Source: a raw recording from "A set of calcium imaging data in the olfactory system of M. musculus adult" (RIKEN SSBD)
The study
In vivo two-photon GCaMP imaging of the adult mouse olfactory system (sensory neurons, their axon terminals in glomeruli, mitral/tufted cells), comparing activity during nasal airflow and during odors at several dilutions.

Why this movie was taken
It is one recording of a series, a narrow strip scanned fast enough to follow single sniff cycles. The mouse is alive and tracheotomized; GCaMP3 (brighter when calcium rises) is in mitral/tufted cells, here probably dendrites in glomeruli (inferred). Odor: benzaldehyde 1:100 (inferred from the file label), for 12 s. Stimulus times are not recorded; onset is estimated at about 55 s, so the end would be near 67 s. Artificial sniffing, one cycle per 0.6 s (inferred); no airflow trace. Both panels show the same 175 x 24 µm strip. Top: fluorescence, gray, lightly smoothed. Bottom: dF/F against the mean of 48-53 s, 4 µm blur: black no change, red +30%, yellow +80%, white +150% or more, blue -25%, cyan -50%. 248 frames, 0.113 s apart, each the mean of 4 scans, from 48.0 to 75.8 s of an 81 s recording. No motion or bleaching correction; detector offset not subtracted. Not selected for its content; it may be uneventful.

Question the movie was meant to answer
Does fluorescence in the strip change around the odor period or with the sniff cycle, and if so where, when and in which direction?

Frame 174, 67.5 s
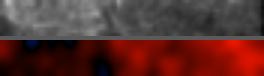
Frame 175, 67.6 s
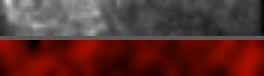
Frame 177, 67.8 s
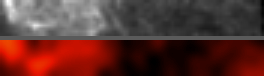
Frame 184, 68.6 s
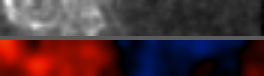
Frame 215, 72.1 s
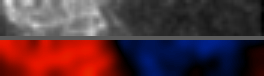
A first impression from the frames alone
Odor decrease is followed by a long raised state with nearly twice the pre-odor sniff swing, built up over several sniffs. Seen: the glomerulus is about 6-11% below baseline during most of the odor. It then climbs over successive sniff-timed crests (about 14-24% at 67.6-67.8 s, 32% at 68.3 s, around 40% later) and stays 20-30% or more above baseline to the end, swinging with each sniff. Inference: the climb over several sniffs and the 8 s duration fit poorly with one rebound burst. One candidate is that benzaldehyde suppresses the receptors of this glomerulus and their airflow-sensitive axons rebound as the odor clears. Odor suppression of mouse sensory neurons is known from other work, but is not shown here. Prolonged release from lateral inhibition, lingering odor acting on another receptor, or a change in arousal are rivals. The notes record the late rise in three other benzaldehyde trials of this field.

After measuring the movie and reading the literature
Quieted glomerulus rebounds in clean-air rhythm after odor
In 4 of 4 trials of one field, a mouse olfactory-bulb glomerulus that was quiet or only slowly recovering during a 12-second odor became brighter than before as the odor cleared, for at least 8 seconds, with a sniff-by-sniff swing 1.5 to 2.2 times larger and timed roughly as in clean air.

Two tests the causal claim needs could not be run: blank-air trials and receptor-axon recordings. The four movies show one glomerulus pair, so this is one case repeated four times.

The right glomerulus is strongly excited from 55.2 s and decays as odor clears near 67.3 s, giving an internal clock. The left one, bright and sniff-locked in clean air, dims and mostly loses its rhythm. As the right one collapses, the left rises and stays raised to the end of the excerpt, over 8 s. This occurs in 4 of 4 trials. In the main trial it goes from about -8% to +34% by decoded dF/F.

The swing also grows in 4 of 4, by 1.5-2.2 depending on trial and readout. In trials 22 and 23 the gray panel gives 1.5-1.6 and the colour panel 2.1-2.2; I cannot say whether it outgrows the mean.

The added test is timing. Between the last 1.5 s of odor and the first 1.5 s after it, the left rhythm jumps 97-160 degrees in 4 of 4 trials; before odor its phase never wanders more than 13 degrees. It lands near its clean-air phase, within about 25 degrees for likely sniff periods and 57 for the widest considered. Some of the weak odor-period rhythm may be light from the neighbour. An odor tail acting as before should have kept the odor-period phase, so I infer that ordinary airflow drives the overshoot.

Several results count against a simple rebound. The left signal leaves its odor floor before clearance in all four trials, by seconds in 21 and 24; trial 24 is already +21%. The deepest suppression does not give the largest rebound, and the two maps barely match. The climb over several sniffs has time constants of 0.5-0.8 s in three trials and 1.3 s in trial 24, against the neighbour's 0.48 s, so clearance and indicator explain much of it.

Motion, saturation and averaging do not explain opposite changes in neighbours or a phase switch. After odor the right glomerulus keeps only 3-8% of its pre-odor swing.

The nearest opened paper, PMC13066794, reports persistent, inverted OFF responses in mitral/tufted glomeruli and names rebound after suppression. PMC3578271 shows rebound firing in odor-inhibited juxtaglomerular neurons. What may be new is the sniff-phase detail. Receptor rebound and release from bulbar inhibition remain equally open. The likely source, Iwata et al. 2017, was not readable and may plot this.

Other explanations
1. Lingering odor exciting another receptor population: about 10%. Against: phase leaves the odor-period value in 4/4 and the neighbour is below baseline by 68-69 s. For: trial 24 has a pre-offset rise whose rhythm is near the neighbour's odor phase (15.9% gray, 11 deg apart), so slow odor-driven excitation may exist before offset. An odor tail acting at another latency is not excluded.
2. Slow recovery or adaptation during odor, continued after it: about 8% as sole cause. For: pre-offset rise. Against: abrupt phase switch and fast step at clearance.
3. Arousal or global state: about 2%. Against: adjacent glomeruli change oppositely, 4/4 lock to clearance. No blank trial.
4. Motion, focus, bleaching: about 1%.
Separate questions, not exclusive with the above:
5. Build-up as clearance plus indicator kinetics: about 60%.
6. Larger swing as a mere consequence of higher level: undetermined; gray ratio 0.99-1.27, colour 1.33-1.65. Detector and display offsets push these in opposite directions.
7. The left rhythm in odor is partly light from the right: plausible in 22-23 (uniform, as large at the edge). This would mean the odor-period phase is the neighbour's and that the left's own rhythm is simply absent. The post-odor phase is unaffected, as the neighbour is then nearly silent.

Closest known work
PMC13066794 (opened), nearest: mouse mitral/tufted glomerular dendrites; ON and OFF responses anticorrelated, OFF activity persists for seconds or longer, rebound excitation after suppression named. Same: sign, cell type, persistence, opposite glomeruli. Differs: GCaMP6f, awake, other odors, 5 s, population vectors. Left as possibly new: sniff-phase switch back toward clean-air timing with a larger swing, and near loss of the neighbour's rhythm; no such result in the passages read.
PMC3578271 (opened): odor-inhibited juxtaglomerular cells, 4 of 7 rebound in firing after offset; different cell type.
PMC8059884 (opened): mitral/tufted suppression nearly always comes with suppressed glutamate input; favours an input origin of suppression; no rebound in passages read.
PMC3610170 (opened): apparent offset responses follow sniff bursts in awake mice. Sniff period here is constant; airflow amplitude is unrecorded.
PMC7335155 (opened): inhibitory odor responses of sensory neurons.
PMC7378796 (opened): sniff-locked sensory and mitral/tufted calcium.
PMC6397952 (not opened, abstract): mitral/tufted cells selective for concentration decrements.

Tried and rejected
Shift/focus (a first attempt in a check stopped on a software argument); saturation; trial-order trend (none); odor suppression map predicting rebound map (r 0.08-0.29); late pre-offset rise having the same map as the offset rise (r 0.41, 0.31, 0.44, -0.06 in 21-24, a check: inconsistent); phase drift after offset (dropped: a 0.002 s period error could give it). My earlier statement that swing grew no more than the mean rested on the gray panel alone and is withdrawn: colour disagrees. Processing: frames average 4 scans (about 5.3 per sniff), which damps swings before and after equally and cannot create a phase switch or opposite changes in two glomeruli. The strip shows a slice of each glomerulus; video compression and display nonlinearity affect percentages; the excerpt stops at 75.8 s, so duration is a lower bound.

